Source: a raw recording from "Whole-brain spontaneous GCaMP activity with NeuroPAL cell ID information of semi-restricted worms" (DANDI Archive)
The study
Young adult C. elegans are held semi-restricted in a microfluidic device while nearly all head neurons are imaged in 3D without a stimulus, to study how spontaneous activity is distributed over identified neurons across the brain.

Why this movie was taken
It is one of several recordings, each from a different animal, made to collect such activity; it was not chosen for any event and may be uneventful. Animal 2308918_04, NeuroPAL strain KDK92. Left panel: GCaMP in neuronal nuclei, brighter when calcium rises. Right panel: same field, TagRFP-T, a calcium-insensitive reference showing where nuclei are and how they move. The NeuroPAL colours used for identification are in a separate image, so no neuron is labelled here. Spinning-disk confocal, maximum projection of 25 planes 1.5 µm apart, so depth is lost and nuclei can overlap. Pixels 0.32 µm. 200 frames, about 0.6 s apart, 0 to 119.2 s; an excerpt (raw frames 868-1067 of 1646). Planes lightly smoothed; fixed contrast set separately for each panel, gamma 0.7; no motion or bleaching correction. The picture may be rotated or mirrored.

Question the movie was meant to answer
Without a stimulus, which head nuclei, if any, change in GCaMP brightness, when, and are the changes distinguishable from movement seen in the red channel?

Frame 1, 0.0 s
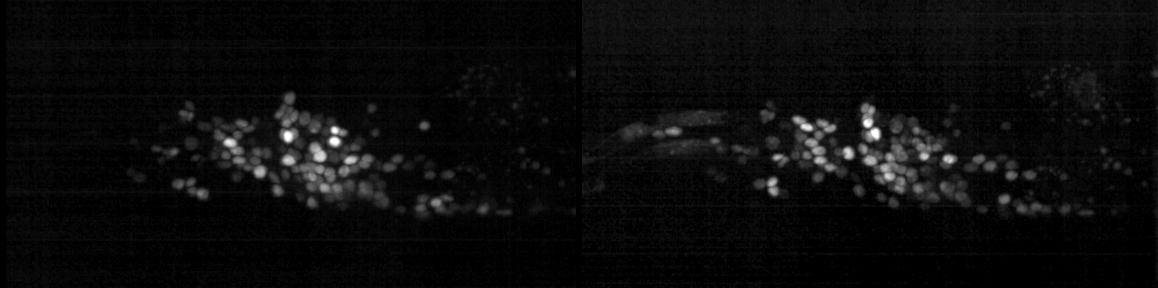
The head nervous system of a young adult worm is at work here: roughly two hundred neurons whose cell bodies cluster in ganglia around the pharynx and send neurites into the nerve ring, the main synaptic neuropil. In this panneuronal strain, only nuclei are marked. The elongated TagRFP-T structures probably lie toward the nose, while the thinning row of nuclei at the other end probably belongs to the retrovesicular ganglion and ventral cord. The sparse gap between the anterior group and the larger group behind it is probably where the nerve ring passes.

Most C. elegans neurons signal with graded potentials. Depolarization opens voltage-gated calcium channels, and nuclear GCaMP follows the calcium with a lag, over seconds. In other whole-brain recordings, groups of command and motor neurons switch together between states linked to forward and backward movement, even without a stimulus. This recording asks whether such activity arises here.

At this moment GCaMP is uneven: a few nuclei behind the gap are much brighter than their neighbours, and some are not matched by equally bright TagRFP-T. Those cells may hold high calcium, but expression also differs between neurons, so a single frame cannot separate activity from baseline; changes over time, against the reference, can.

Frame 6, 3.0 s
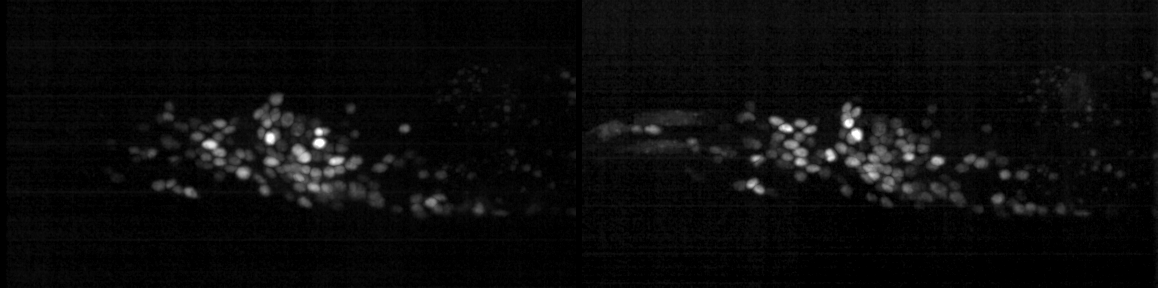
The head is sliding and stretching toward the presumed nose while its neurons' calcium stays roughly steady. TagRFP-T nuclei barely move for the first second, then drift faster and are still moving at 3.0 s. The anterior and main ganglia have advanced about 5 µm, but the ventral row behind them only 1-2 µm, so the tissue between has lengthened rather than the whole animal simply shifting. A pair of anterior nuclei also tilts as it is carried along. Probably the body-wall muscles are changing tension, easing the head forward against the device; pharyngeal movement could contribute, but muscle is not imaged.

GCaMP nuclei follow the same displacement. The few bright cells behind the gap stay brightest, and no nucleus clearly rises or falls beyond flicker. Calcium in the motor circuit driving this movement may have changed earlier or too little to see in nuclei. The persistent brightness could be high baseline expression or sustained calcium; three seconds cannot tell which.

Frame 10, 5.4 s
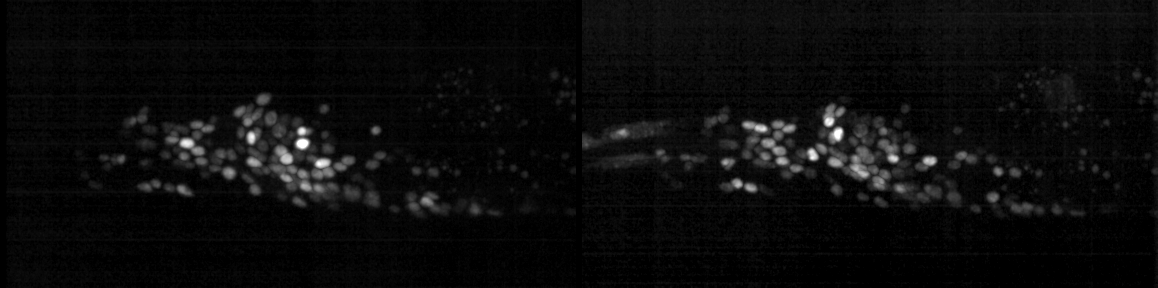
The head is still advancing toward the presumed nose, its anterior ganglion at about 3 µm/s, and it is now clearly deforming. Dorsal nuclei of the anterior ganglion move about 8 µm, the front of the main ganglion about 6 µm, and the retrovesicular and ventral cord row only 1-2 µm. Anterior TagRFP-T pairs turn to lie more along the body axis, and the ventral-side pair draws apart. The earlier reading of simple lengthening should therefore be widened to include dorsoventral shear, as a head bend or slight roll would give. Unequal dorsal and ventral muscle tension probably drives it, with the device restraining the body.

Calcium is beginning to diverge between neurons. Two neighbours on the dorsal side of the main ganglion's front dim by about 15-25%, and so does a neuron in the gap ahead of the ganglion, while their TagRFP-T changes less. Several cells falling together makes overlap a weaker explanation, though the shearing tissue still calls for caution. The rear one of the two brightest neurons instead rises, and the other holds, so not every bright cell is just highly expressing.

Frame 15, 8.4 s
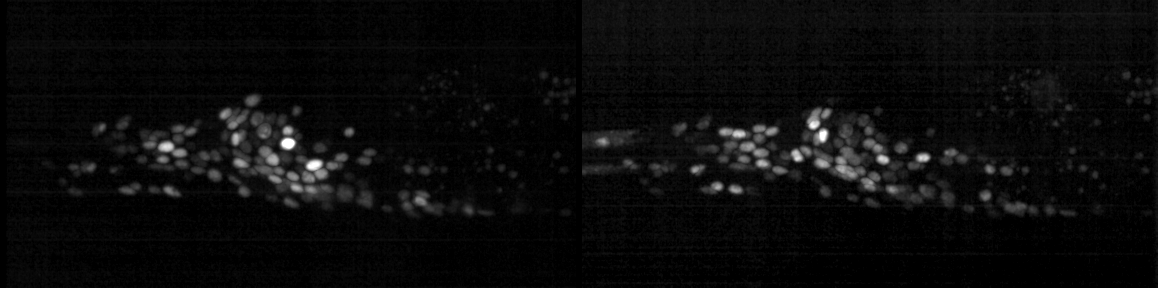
A set of neurons is losing calcium together while the head is drawn further toward the presumed nose. The two neighbours on the dorsal side of the main ganglion's front, the neuron in the gap ahead of them, a small dorsal neuron beside the brightest one, and a pair in the middle of the ganglion all dim, most by 25-45% since 5.4 s. Their TagRFP-T changes far less. Meanwhile the two brightest neurons hold or rise to the top of the display range, and a dorsal neuron at the ganglion's front brightens. Cells moving in opposite directions within the same tissue are probably changing activity; displacement or focus would not readily separate them. Such opposition resembles a change of motor state, but the cells are unidentified.

The advance is not steady: TagRFP-T nuclei almost stall between 6.0 and 6.6 s, then move on. The anterior ganglion travels about 6-7 µm, the front of the main ganglion about 4 µm and the retrovesicular row about 2 µm, so the presumed nerve ring region stretches by roughly 2 µm. Dorsal nuclei of the anterior group still outrun the ventral pair, so shear continues.

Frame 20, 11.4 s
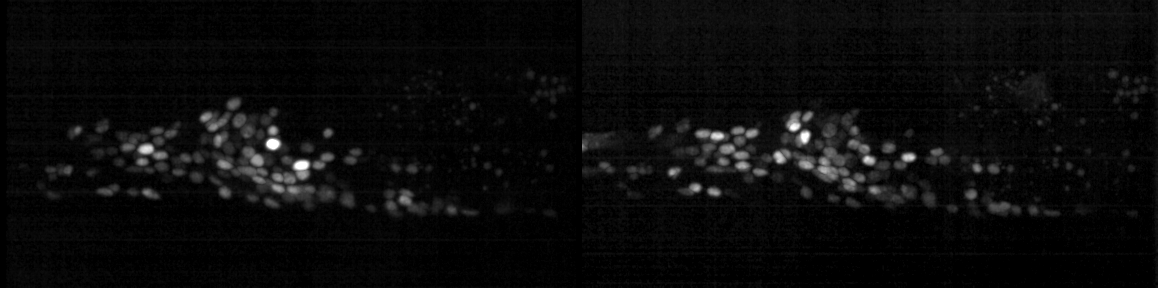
The animal's head now moves more as a unit, where before it mainly stretched. TagRFP-T nuclei almost pause between 9.0 and 9.6 s, then accelerate, covering about 3 µm in the final 0.6 s alone. Over the whole interval the anterior ganglion advances about 6-7 µm, the front of the main ganglion 5-6 µm and the retrovesicular row, which had lagged, roughly 4-5 µm. The presumed nerve ring region lengthens by only about 1 µm more. Probably the trunk behind is now pushing or slipping forward against the device, letting the ventral row catch up; head muscle tension alone would not readily carry it along.

The coordinated calcium fall continues through this lurch. The front dorsal-side neighbours, the small dorsal neuron and the mid-ganglion pair keep dimming, and the neuron in the gap drops to about a quarter of its starting GCaMP, with much less TagRFP-T change. The two brightest neurons stay at the display ceiling, so any further rise is hidden, and the dorsal front neuron that had been rising reaches its peak near 10 s. Activity is therefore being redistributed among a subset of neurons, starting before the lurch and so not simply caused by it.

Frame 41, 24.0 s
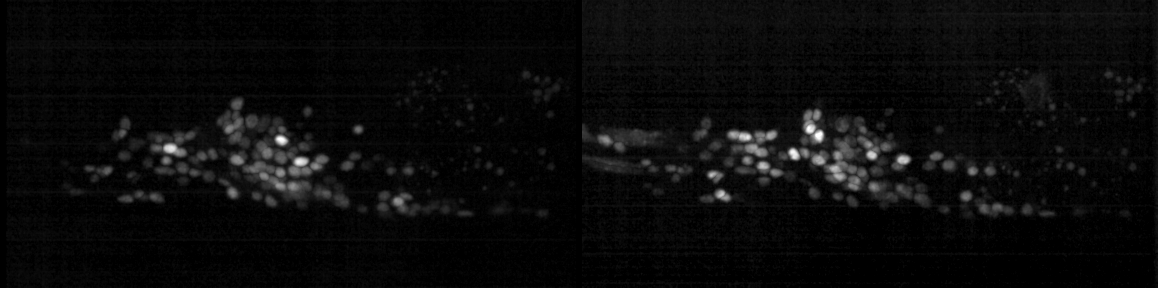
The animal has stopped advancing and pulled its head back. TagRFP-T nuclei move forward until about 13-14 s and hold almost still to about 17 s. The anterior ganglion then retracts about 9 µm by 19.8 s, re-advances about 3 µm by 21.6 s and retracts about 6 µm again by 24.0 s. Net of this, it ends 7-8 µm behind its 11.4 s position, while the retrovesicular row ends about 2 µm ahead. The presumed nerve ring region and the front of the main ganglion are therefore compressed, opposite to the earlier stretch. Head muscle contraction probably shortens the tissue, though a brief backward push is possible.

The set of neurons that had been losing calcium reaches its low point. Of the two brightest main-ganglion neurons, the rear one dims by about 20% from about 16 s onward, while the other stays near the display ceiling apart from a brief dip during the retraction. The pair therefore does not fall together. A small, isolated ventral neuron below the ganglion's front brightens during the forward hold, peaks at about 17-18 s as retraction starts and fades afterwards, with steady TagRFP-T; this is a first hint of activity linked to the stroke.

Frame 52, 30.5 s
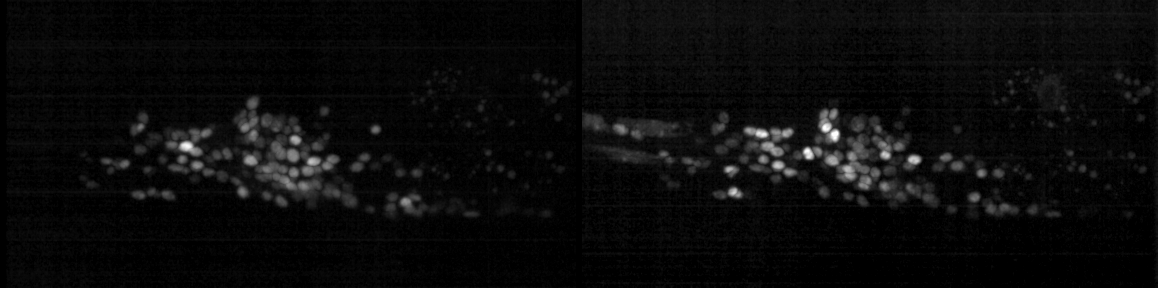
The two brightest main-ganglion neurons now decline together, losing roughly 25-40% of their GCaMP between 24.0 and 30.5 s. They dim through both directions of head movement, while surrounding TagRFP-T nuclei stay bright and the bright anterior GCaMP nucleus persists. Displacement or bleaching alone would not readily explain that, so these neurons are probably repolarizing, with slow calcium clearance setting the pace. Other cells begin to move the opposite way: a mid-ganglion neuron roughly doubles its GCaMP, and from about 28 s the two front dorsal-side neighbours and the front-edge neuron on the ventral side turn upward from their minimum. This may be the start of a second activity state, though the gains are still small.

The head meanwhile makes a forward-then-back stroke. After a further 2 µm of retraction it eases forward, then faster, advancing about 7-8 µm in all by 28.2 s. The anterior ganglion then snaps back 10-11 µm, ending about 5 µm behind where it was at 24.0 s, while the retrovesicular row ends 2-3 µm back. Alternating head-muscle contraction and relaxation probably drives this, with some slip of the trunk.

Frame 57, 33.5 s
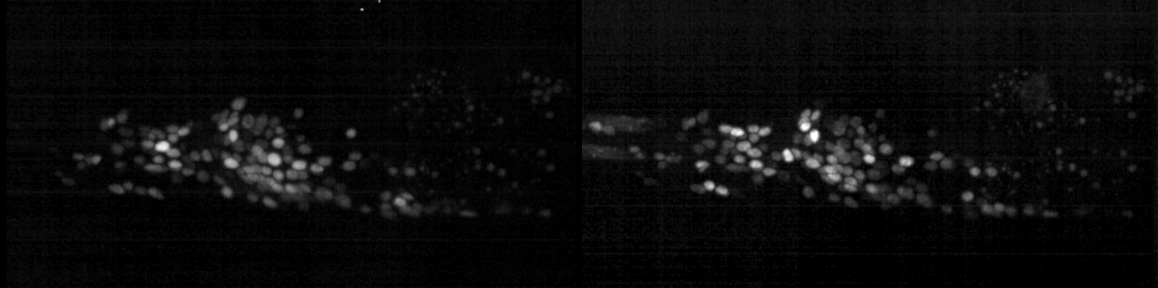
A set of main-ganglion neurons is gaining calcium together while the head reverses its stroke and pushes forward again. The mid-ganglion neuron that began rising earlier brightens by more than half, the two front dorsal-side neighbours by about 60-70%, and the front-edge neuron on the ventral side by about 20%, while their TagRFP-T stays nearly constant. Their rise began before this stroke and while the head was moving the other way, so the stroke does not explain it. The two formerly brightest neurons keep fading, which makes this an exchange between groups and not a general brightening. The bright anterior neuron persists.

TagRFP-T nuclei hardly move until about 31.1 s, begin advancing by 31.7 s and then travel at roughly 4 µm/s. The anterior ganglion covers 7-8 µm and the front of the main ganglion about 6 µm, while the retrovesicular row moves about 2 µm. Most of the lengthening therefore lies between the main ganglion and that row, which relieves the earlier compression. The ventral anterior pair, overlapped at first, also separates. Relaxation of shortened head muscle, with elastic recoil, probably contributes, though active pushing by the trunk is possible.

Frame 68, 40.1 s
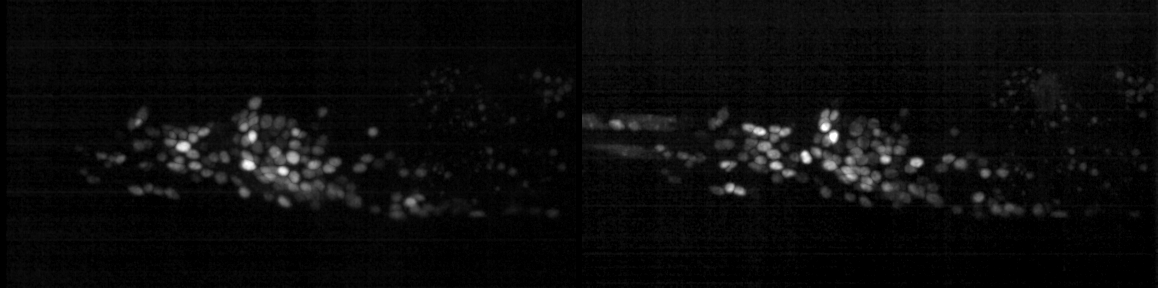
The second group of main-ganglion neurons reaches high activity. The front-edge neuron on the ventral side gains about 55% in GCaMP, a mid-ganglion neuron on the ventral side more than doubles, and the two front dorsal-side neighbours gain about 40%, while matching TagRFP-T changes little. The more dorsal mid-ganglion neuron that rose first peaks near 34-38 s. The shared rise persists through strokes in both directions, so it is probably a coordinated depolarization of several cells, not overlap or movement. The early bright pair continues to fade, so the two groups now have opposite levels. A shift between motor states would fit, but which state each group belongs to is unknown. Toward 40 s the small dorsal neuron next to the early pair also starts to brighten.

The head meanwhile oscillates: the anterior ganglion retracts about 6 µm by 35.9 s, advances about 8 µm by 37.7-38.3 s, then falls back about 8 µm between 38.9 and 40.1 s. The retrovesicular row ends only about 3 µm back, and the ventral anterior pair overlaps more when retracted. Repeated head-muscle shortening and relaxation against a partly held trunk would probably produce this.

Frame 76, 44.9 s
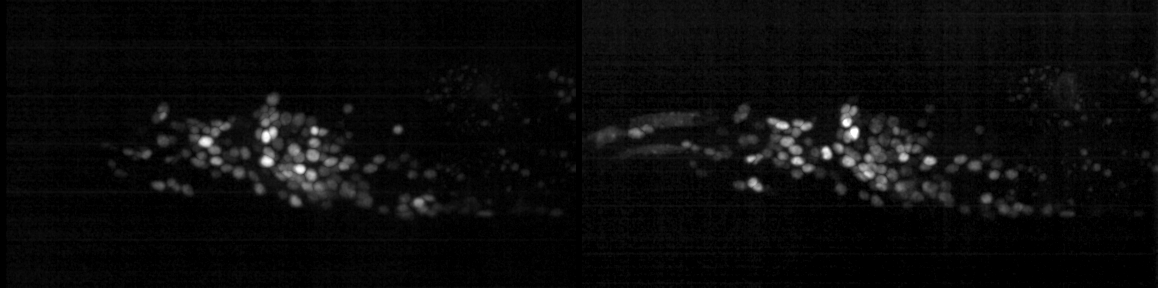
The nose bends toward the ventral side before the head pulls back again. The elongated TagRFP-T structures, nearly straight at 40.1 s, already tilt by 41.9 s and curve more by 44.9 s, while the anterior ganglion shifts about 1.5-2 µm dorsally and its ventral pair turns more steeply. Stronger ventral than dorsal head-muscle contraction would probably do this, though some roll could add to it. Retraction is stepwise: nuclei at the front of the main ganglion move back by 40.7 s, creep forward until 43.1 s, then retract about 6 µm, half of it in the last 0.6 s. The retrovesicular row gives only 2-3 µm.

The neurons that were bright at the start of the movie are switching back on. The small dorsal neuron gains more than half in GCaMP, the gap neuron nearly doubles from a low level, and the front dorsal-side neuron gains about a third, with little TagRFP-T change. One of the early bright pair turns upward by 44.9 s. The front-edge and ventral mid-ganglion neurons stay high, the first dimming very slightly, while the dorsal mid-ganglion neuron that led the previous rise falls. Activity is thus passing between groups again, over seconds and before the last fast retraction.

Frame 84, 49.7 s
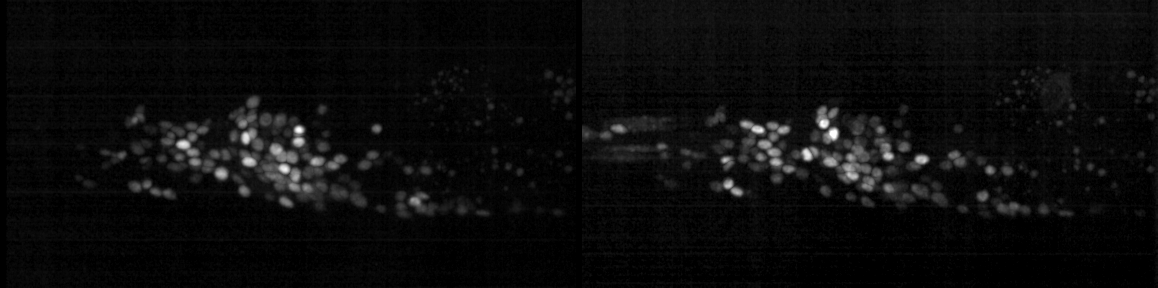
Two groups of neurons exchange activity while the nose bend relaxes and the head extends. The small dorsal neuron and its neighbour, one of the pair bright at the start, rise within seconds to be among the brightest, the gap neuron doubles, and a mid-ganglion neuron rises with them. Over the same seconds the front-edge neuron dims by about 20%, the ventral mid-ganglion neuron by about a quarter before it begins to recover, and one front dorsal-side neuron by about a third. TagRFP-T in these nuclei stays nearly constant, so movement alone would not make them diverge. The exchange begins before the advance and is probably a brief return of the initial state; it is the clearest sign so far of opposing groups, although identities are unknown. The anterior neuron stays bright.

The elongated TagRFP-T structures stay curved through 46.7 s, then straighten almost completely by 49.7 s, as ventral head muscle probably relaxes, though reversed roll could contribute. Retraction continues about 2 µm to 45.5-46.1 s. The advance then comes in steps, with a stall at 47.3-48.5 s; net, the anterior ganglion gains about 7 µm, the main ganglion's front about 6 µm and the retrovesicular row only about 1 µm.

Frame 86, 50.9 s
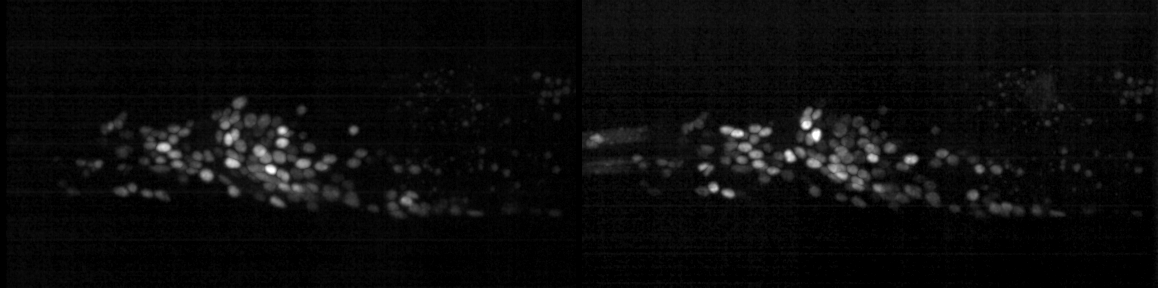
The exchange between neuron groups begins to turn back as the head finishes its forward thrust. Since 49.7 s the small dorsal neuron, its neighbour and the gap neuron have each lost about 5-12% of their GCaMP, while the ventral mid-ganglion neuron brightens by about 10% and the front-edge neuron has stopped falling. Two frames are too few to establish this alone, but opposite changes in cells carried by the same thrust favour calcium over motion. The anterior neuron stays bright.

The fast advance continues to 50.3 s, when TagRFP-T nuclei in the anterior ganglion have gained about 4 µm, and slows to about 2 µm over the next 0.6 s; the front of the main ganglion gains 5-6 µm in all. The retrovesicular row follows by about 3 µm, so trunk slip probably accompanies head extension. The elongated anterior structures, almost straight at 49.7 s, now slope ventrally toward the nose, and the anterior ganglion shifts about 1 µm ventrally. Renewed ventral head-muscle contraction probably does this, though roll could contribute. Bending now coincides with extension, so it is not tied to retraction.

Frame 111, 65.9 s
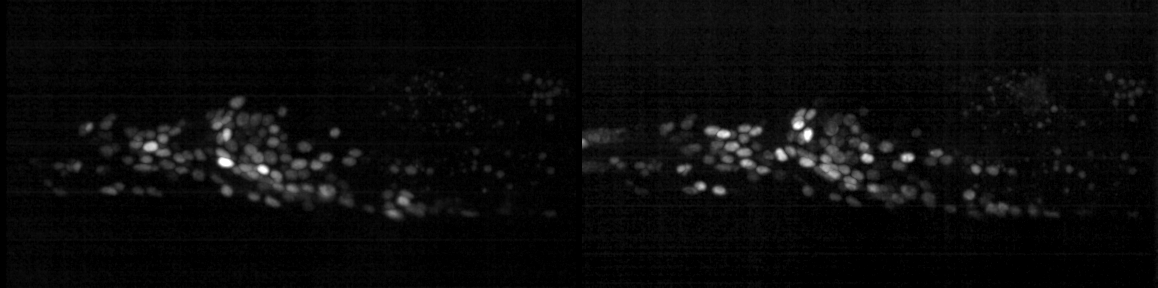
The neuron groups complete an exchange in opposite directions. The front-edge neuron brightens by 53 s, reaches the display ceiling by about 55 s and holds there through 65.9 s, and the ventral mid-ganglion neuron follows the same course; both were also bright near 40 s, before dimming at 46-50 s. Meanwhile the small dorsal neuron, its neighbour and the gap neuron lose most of their GCaMP, the last by 55.7-58.7 s, and a mid-ganglion neuron falls too. A retrovesicular neuron brightens about threefold, peaking near 60 s. TagRFP-T changes far less in these nuclei, so sustained depolarization in one group and repolarization in the other are likely. In other restrained worms, forward- and backward-associated neurons are likewise anti-correlated over long periods (PMC13661047); which group would be which here is unknown.

The anterior ganglion meanwhile advances to about 52 s, retracts about 5 µm by 55.1 s, advances 9 µm by 59.3 s, retracts 7-8 µm by 62.9 s and advances 6 µm again, while the retrovesicular row moves about 1-4 µm. The plateau outlasts these strokes. The small ventral neuron below the ganglion's front, in contrast, peaks at 62 s, just after the forward hold ends.

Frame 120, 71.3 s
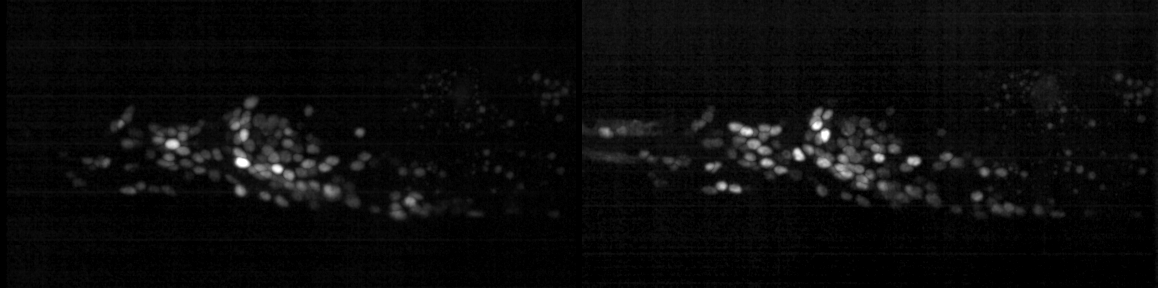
The pair of active main-ganglion neurons holds its calcium through another complete head stroke. The front-edge and ventral mid-ganglion GCaMP nuclei remain the brightest in the ganglion, as they have since about 56-59 s, and neither visibly changes when the head reverses direction. Sustained depolarization lasting longer than single strokes remains the best reading, although the saturated display would hide small changes. The anterior neuron also stays bright and the dorsal neurons do not recover. Only the small ventral neuron below the ganglion's front follows the stroke: it gains about a third during the forward hold and peaks near 70 s as retraction begins, with steady TagRFP-T.

The head eases forward by about 2 µm and nearly rests until about 69.5 s. It then retracts quickly: by 71.3 s the anterior ganglion has moved back about 9 µm and the main ganglion's front about 6 µm, while the retrovesicular row gives 2-3 µm. TagRFP-T shows the ventral anterior pair drawing together and the presumed nerve ring gap narrowing. Head muscles probably shorten on both sides against a partly held trunk, since the elongated anterior structures stay nearly straight, without the ventral bend of 44.9 s.

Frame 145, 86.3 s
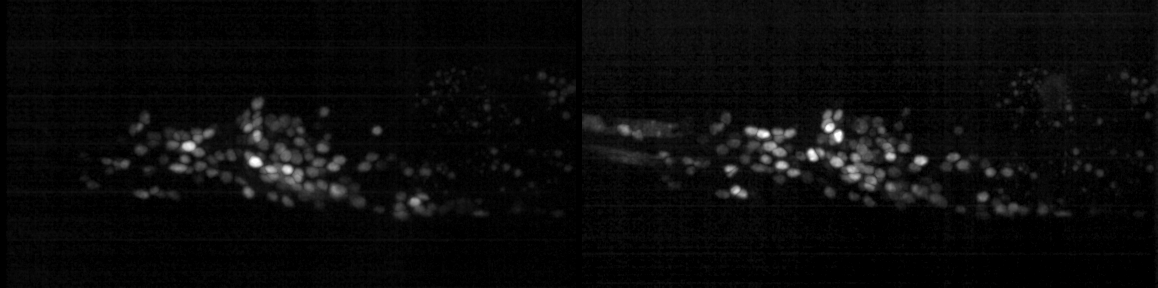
The front-edge and mid-ganglion neurons, active together for about 15 s, may be parting. The front-edge GCaMP nucleus stays at or near the display ceiling through two more full head strokes, so its depolarization has probably now lasted about 30 s. The ventral mid-ganglion nucleus loses about 10-15% between 71.3 and 86.3 s, but its TagRFP-T falls by a similar fraction, so focus or overlap could explain much of this and it remains a candidate. The anterior neuron stays bright. Another, elongated nucleus on the ventral side of the anterior ganglion begins to brighten from about 80 s, more than its TagRFP-T does, so one more neuron is probably becoming active; no group switches with it.

The head advances, with the anterior ganglion gaining about 5-6 µm by 76.1 s, then retracts 7, re-advances 5 and retracts about 9, mostly by 83.9 s. The main ganglion's front follows with smaller strokes and the retrovesicular row ends about 2 µm back, again fitting head-muscle shortening against a partly held trunk. By 86.3 s the elongated anterior structures slope toward the presumed dorsal side, opposite to the earlier ventral bends. Dorsal head muscle probably now dominates, though roll could contribute.

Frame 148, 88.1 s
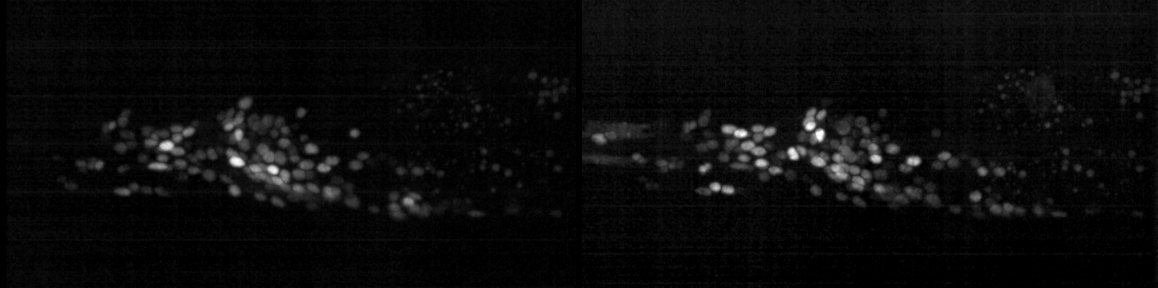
The head extends toward the presumed nose again and its dorsal bend relaxes. TagRFP-T nuclei in the anterior ganglion move only about 1 µm by 86.9 s, then more than 2 µm in each 0.6 s step, gaining about 6 µm in all. The main ganglion's front gains about 5 µm, the retrovesicular row only about 2. A lone nucleus dorsal and posterior to the main ganglion travels about 6 µm, well ahead of the ventral row below it, while the elongated anterior structures level out and the ventral anterior pair separates. Greater advance on the dorsal side fits dorsal head muscle relaxing and lengthening, with some trunk slip, though reversed roll could contribute.

Calcium does not visibly follow this fast stroke. The front-edge and anterior neurons stay bright, and a mid-ganglion GCaMP nucleus still stands out, so the easing suspected there is not progressing and may partly have been overlap. No group of neurons switches.

